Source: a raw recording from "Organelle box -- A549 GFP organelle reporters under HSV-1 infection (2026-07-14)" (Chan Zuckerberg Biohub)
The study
Live A549 human lung adenocarcinoma cells, each well carrying one GFP-tagged organelle marker, are left uninfected or given mCherry-tagged herpes simplex virus 1 (HSV-1) at MOI 3 and imaged by spinning-disk confocal every 3 h.

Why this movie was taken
It is one of 32 infected fields (wells C4, D4) filmed with GFP-tagged MAP1LC3B, a marker for autophagosomes; 18 uninfected fields (wells A4, B4) are controls. The collection records organelle reporters with and without virus; this field was not chosen for what it shows. Top left: GFP, a maximum projection that may not span the cells' whole depth. Top right: label-free phase, one plane. Bottom left: virus mCherry, which fills infected cells, one plane. Bottom right: Hoechst (DNA), one plane. Seven frames, at 0, 3, 6, 9, 12, 15 and 18 h after virus was added; 0.351 µm per pixel. Fluorescence has gamma 0.7 and fixed contrast; the brightest parts can saturate. No correction for bleaching, drift or focus. Cells can move, divide or detach unseen between frames; fields of one well may overlap.

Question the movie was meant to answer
Over 18 h after virus addition, do the GFP-MAP1LC3B pattern, cell shape, nuclei or mCherry signal change, and if so when and in which cells?

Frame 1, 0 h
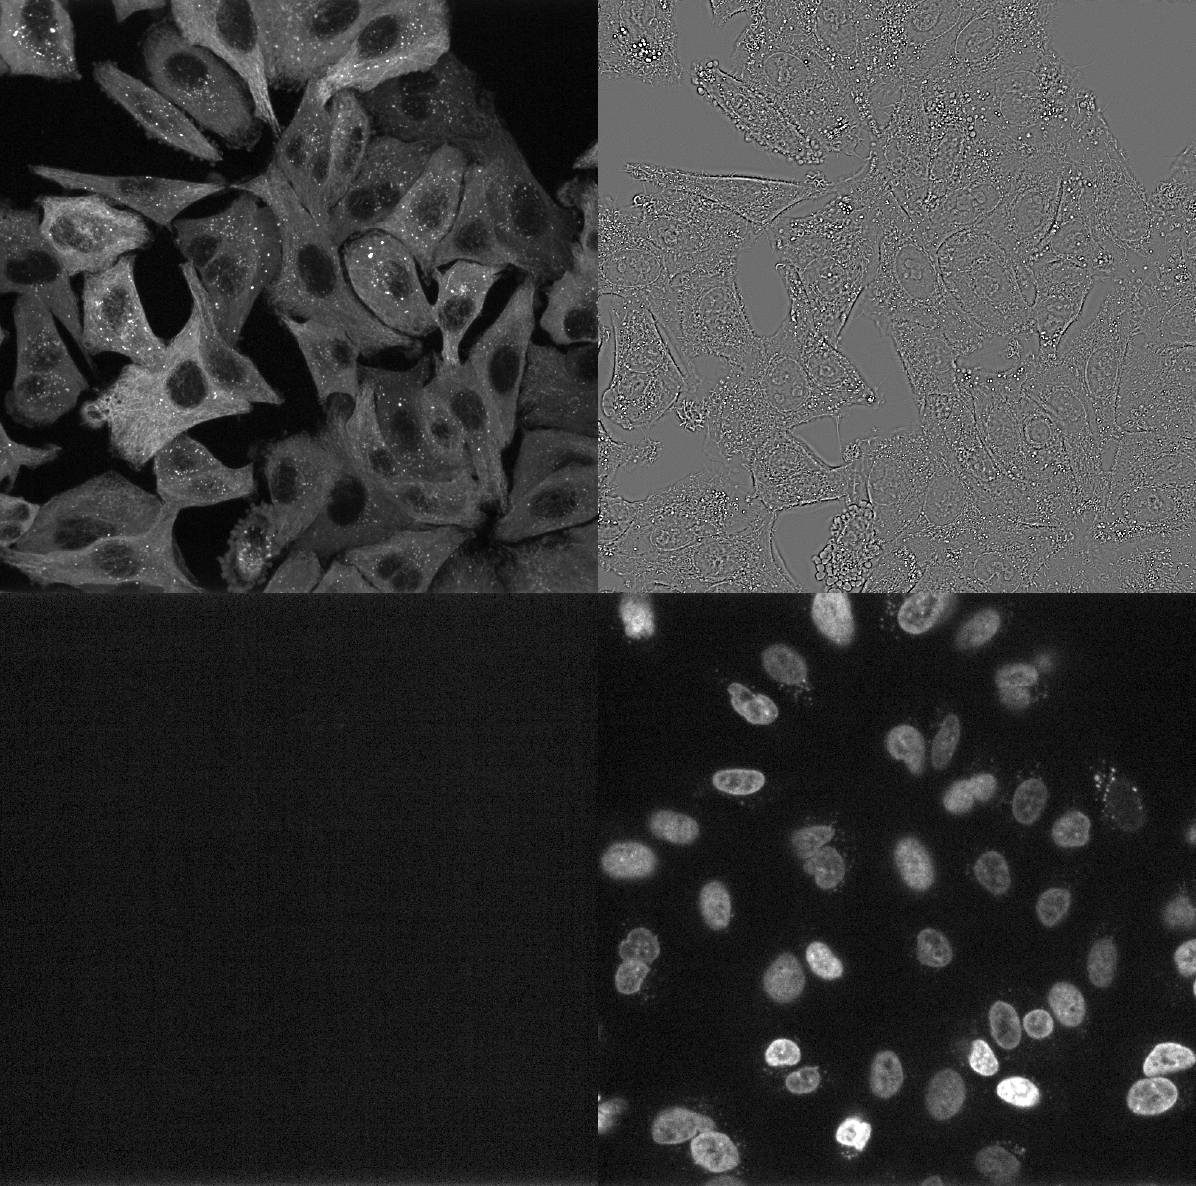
These A549 cells, a lung epithelial tumour line, report autophagy through GFP-tagged MAP1LC3B. LC3B is normally mostly soluble; when autophagy runs, its lipidated form is attached to forming autophagosome membranes, which later fuse with lysosomes. Puncta therefore show a balance between formation and clearance, not flux, and some could be protein aggregates. HSV-1 enters by membrane fusion, delivers its genome to the nucleus and takes over transcription; in other work its ICP34.5 protein binds Beclin 1 and restrains autophagy in some cell types but has no effect in others, including corneal epithelial cells [PMC9655901]. The experiment asks how the LC3B pattern, cell shape and nuclei change as viral genes switch on.

At 0 h the cells show no sign of viral expression: mCherry is at background everywhere, as expected before new viral protein is made. LC3B is mainly diffuse in the cytoplasm and weaker in nuclei, with scattered puncta in many cells, consistent with basal autophagy. Reporter level and puncta number differ widely between neighbours, so each cell needs its own baseline. Most cells are flat and spread in a layer with gaps, with rounded or lobed nuclei and visible nucleoli. One cell at the lower edge is already contracted and blebbing, with clustered puncta and a small, Hoechst-bright nucleus. Other flat cells have equally bright nuclei, and a blebbing cell also occurs at 0 h in an uninfected well, so this is not evidence of death or of viral replication.

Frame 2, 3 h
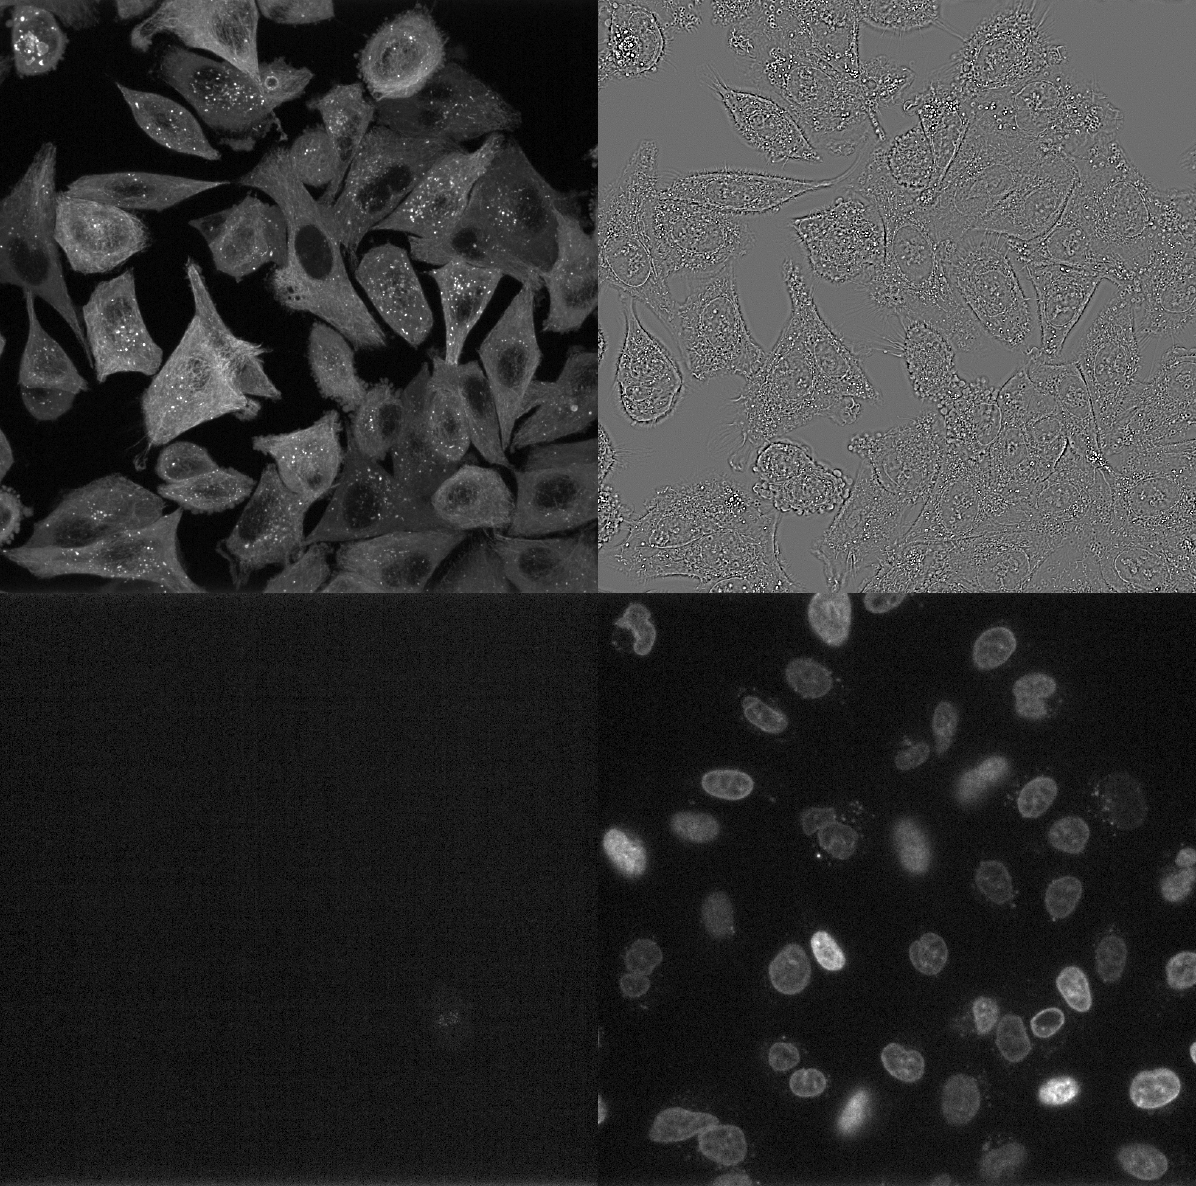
A first cell has probably entered viral gene expression. Faint mCherry appears as small nuclear speckles in one cell in the lower right of the layer, and its Hoechst signal has moved to the nuclear rim, leaving a dark centre; at 0 h this nucleus was more evenly stained. In other work HSV-1 replication compartments push host chromatin outward [PMC6832731], which fits here. Other nuclei keep central DNA staining and no clear mCherry, though infection could precede detectable signal.

Many cells have pulled in their edges, some becoming rounder or spiky, so the layer covers about 67% of the field instead of 76%. Cells in two uninfected wells spread further over the same 3 h, so retraction goes with virus addition, although these cells lack visible mCherry; incoming virus, early infection or the inoculum itself could cause it.

LC3B puncta brighten rather than multiply: the brightest ones rise from 84 to 112 in the field while fine ones become slightly fewer. Bright puncta fall over this interval in the uninfected wells. More LC3B may be gathering per structure through faster formation or slower clearance, although retraction also stacks puncta in the projection.

The blebbing cell at the lower edge has respread and is flat again, so its blebbing was reversible.

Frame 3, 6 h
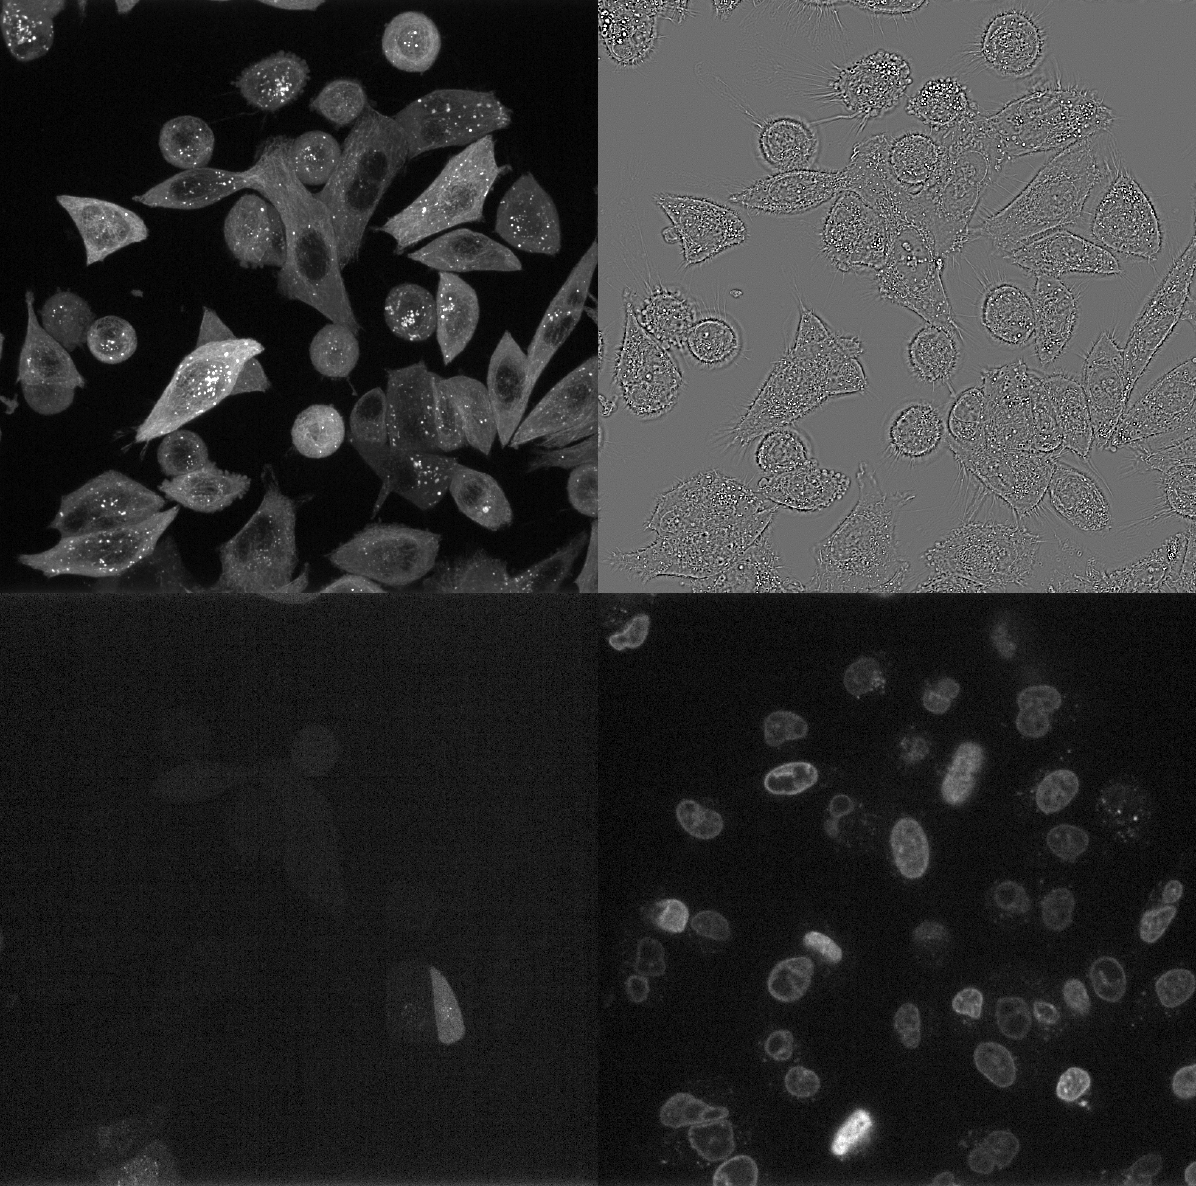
HSV-1 gene expression is now advancing, unevenly from cell to cell. The cell with nuclear speckles at 3 h now appears to be filled with mCherry, while its neighbour and a few cells near the lower edge and upper centre show weaker signal, some of it speckled. More nuclei have rim-weighted Hoechst with darker interiors, several in cells without clear mCherry, so infection is probably wider than the reporter shows.

Cell retraction has sped up: many flat cells are now spheres or compact wedges, some with thin, spiky processes, and the layer has broken into islands. Most rounded cells with visible DNA keep interphase-like nuclei, arguing against mitosis. Viral disruption of cytoskeleton and adhesion is likely, though stress could contribute.

In several cells LC3B has shifted from fine scattered puncta to fewer, larger, often clustered ones, notably in the bright cell left of centre. Autophagosomes may be clustering or clearing slowly; aggregation, or rounding seen in projection, could look similar. Large puncta also occur without visible mCherry, so LC3B change does not simply track reporter level.

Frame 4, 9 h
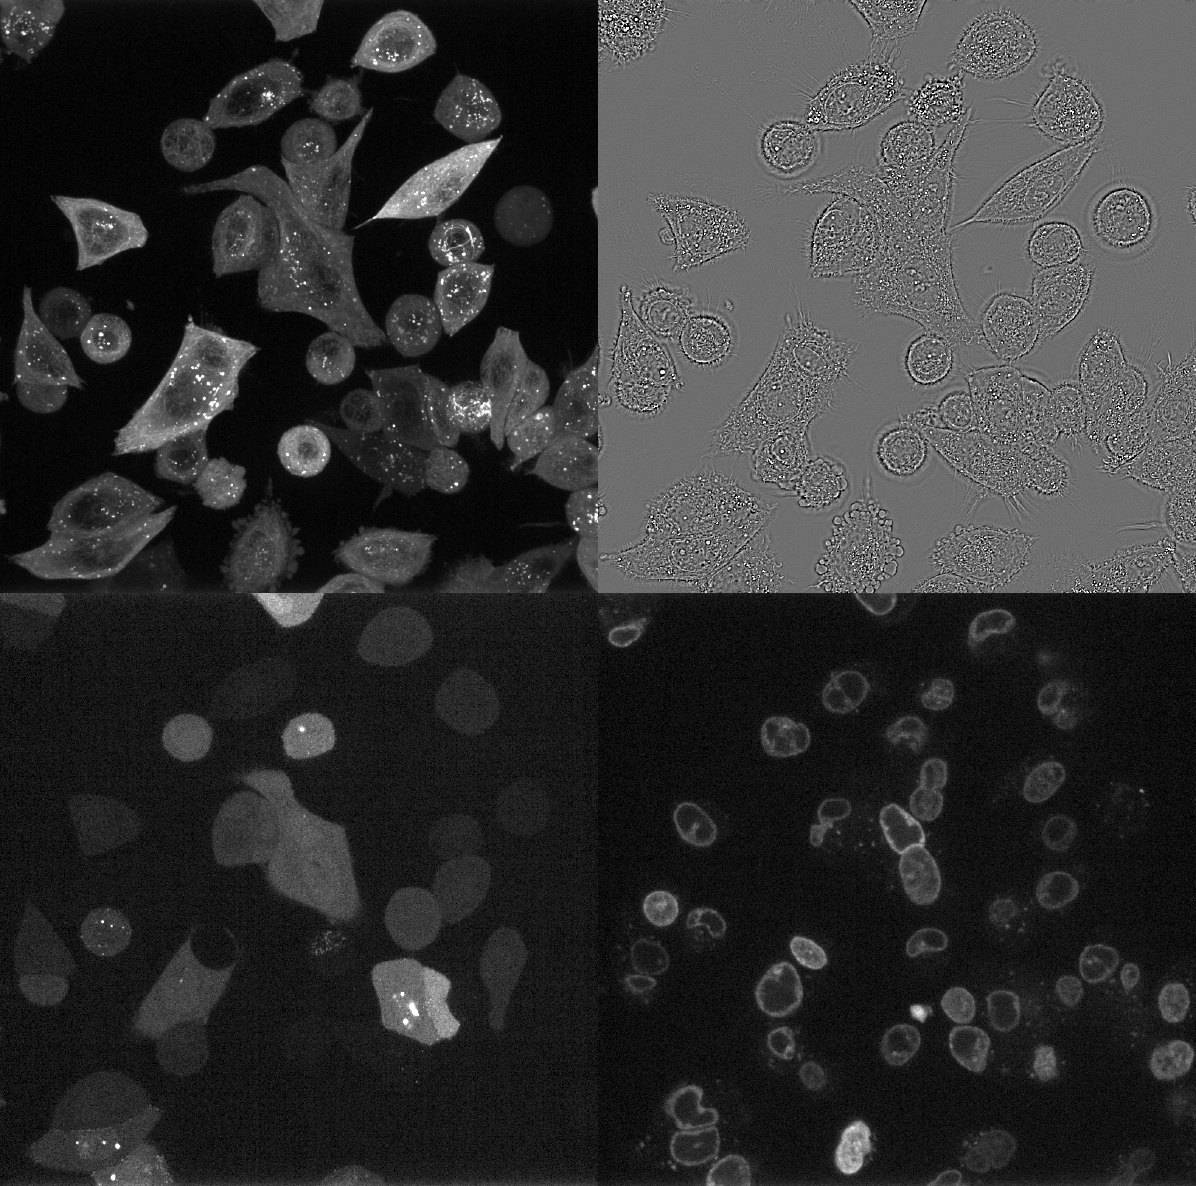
HSV-1 gene expression has now spread through much of the field: mCherry is detectable at roughly two thirds of nuclei, at very different levels, so infection is advancing asynchronously. The neighbour that was speckled at 6 h now carries large, intense nuclear bodies, perhaps merging replication compartments, while a rounded cell between it and the large central cell shows only nuclear speckles, probably an earlier stage. Chromatin is rim-weighted in about half the nuclei, some of them crescent-shaped.

The large central cell has most likely fused with the elongated cell that touched it at 6 h. That cell is gone, its rim-stained nucleus lies against the central cell's own less marginated one, and mCherry and LC3B run across both without the sharp border seen between other neighbours. HSV-1 glycoproteins at the cell surface can mediate cell-to-cell fusion [PMC8472851]; one cell sliding over the other is less likely. LC3B puncta increase in the merged cell, but the partner brought many, so this need not be new autophagosome formation.

Two rounded cells on the right show bright LC3B curves and networks. These could be elongated autophagic membranes, filament-associated LC3B or aggregates; one has weak mCherry and the other none clear, so reporter level does not predict the pattern.

Rounding is not one-way: a sphere near the top has probably respread despite expressing mCherry. The lower-edge cell that blebbed at 0 h and then respread blebs again without visible mCherry; its nucleus is bright but not condensed, so recurrent stress fits better than early death.

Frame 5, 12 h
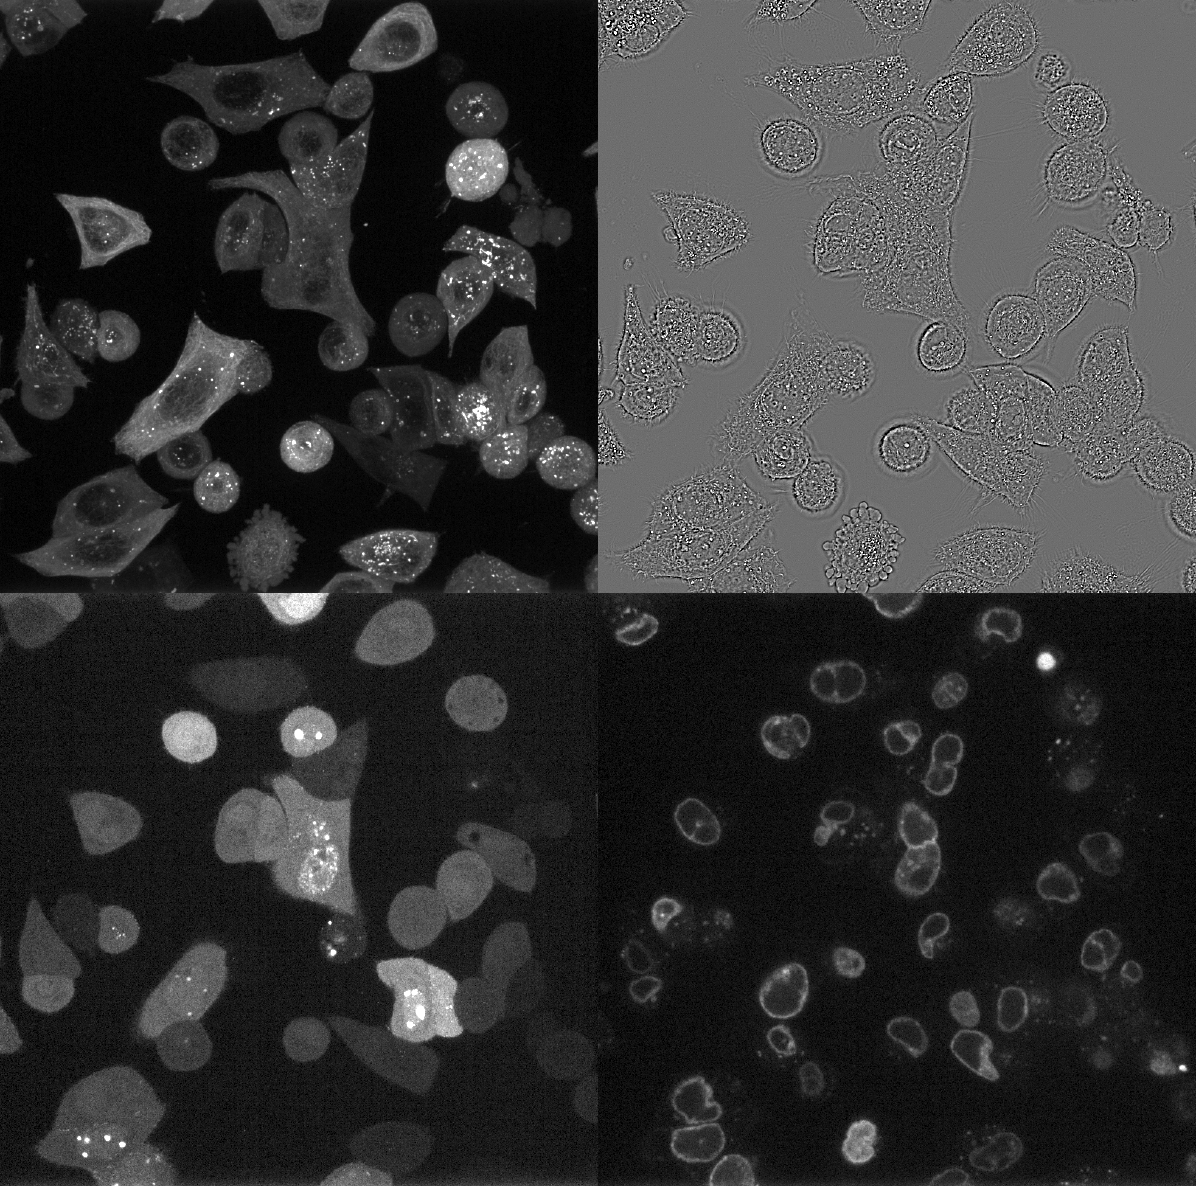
HSV-1 gene expression now reaches most cells: mCherry is visible at more than four fifths of nuclei and stronger in many that were faint at 9 h. The rounded cell with fine nuclear speckles now has larger, brighter bodies, consistent with replication compartments growing, though the single plane may simply cut it differently. The large central cell was diffusely mCherry-positive first and only now shows speckles, which lie mainly over both of its nuclei. The two nuclei entering this stage together fits a shared, fused cytoplasm, and speckles do not always mark the start of mCherry expression.

LC3B responses diverge. In the central cell and the bright cell left of centre, many large puncta have gone, leaving diffuse or faintly fibrous signal; clearance, or less formation under viral restraint, could explain this. Puncta multiply in a weakly mCherry-positive cell near the lower edge and stay dense in the right cluster. The rounded cell with LC3B curves has probably respread, now with puncta, arguing against stable filaments.

A dim rounded cell at upper right, weakly mCherry-positive since 9 h, has broken into several bodies, perhaps dying. A small body with condensed, Hoechst-bright DNA also appears at upper right. The spindle cell near them has apparently rounded, with a small mCherry focus over its nucleus but little filling of the cytoplasm. The lower-edge cell is still blebbing without detectable mCherry.

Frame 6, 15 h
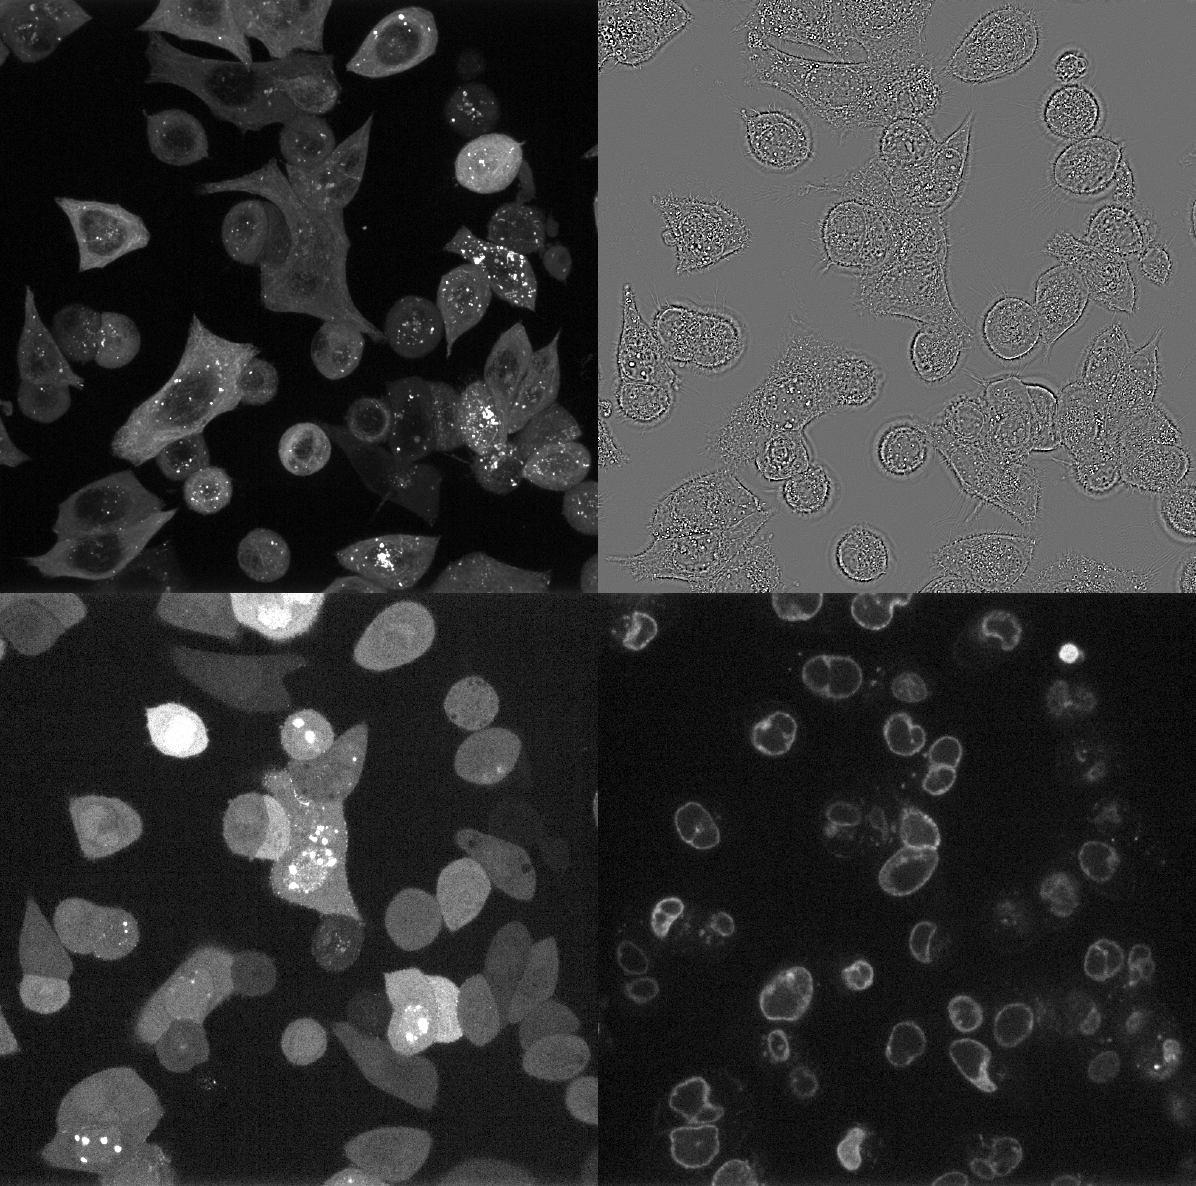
HSV-1 gene expression keeps rising, and mCherry has strengthened in the lower-right cluster, the left-hand pair and, most steeply, a rounded cell at upper left that is now putting out pointed edges. Several others are also flatter, so rounding remains partly reversible despite expression.

LC3B puncta fade as mCherry appears in some cells: the brightest upper-right sphere loses most of its large puncta and becomes more diffuse. Viral restraint of autophagosome formation, or clearance, could explain this, though partial flattening may have brought its mCherry into the imaged plane. The lower-edge cell with many puncta instead gathers them into a central cluster while mCherry rises, so responses still differ.

In the fused central cell, mCherry bodies over both nuclei have enlarged, fitting replication compartments, while an arc lies outside the nuclei along the border with the cell above. The small rounded cell beneath it has gone the other way, back from large bodies to fine speckles. Its bodies either dispersed or left the imaged plane, so body size in one plane is an uncertain guide to stage.

The blebbing lower cell is now a smooth sphere with a lobed nucleus and no detectable mCherry, so blebbing did not mean immediate death. Where the upper-right cell broke up, a rounded body now holds LC3B puncta and a faint nucleus beside smaller fragments, so part of that cell may have survived, unless a neighbour moved in.

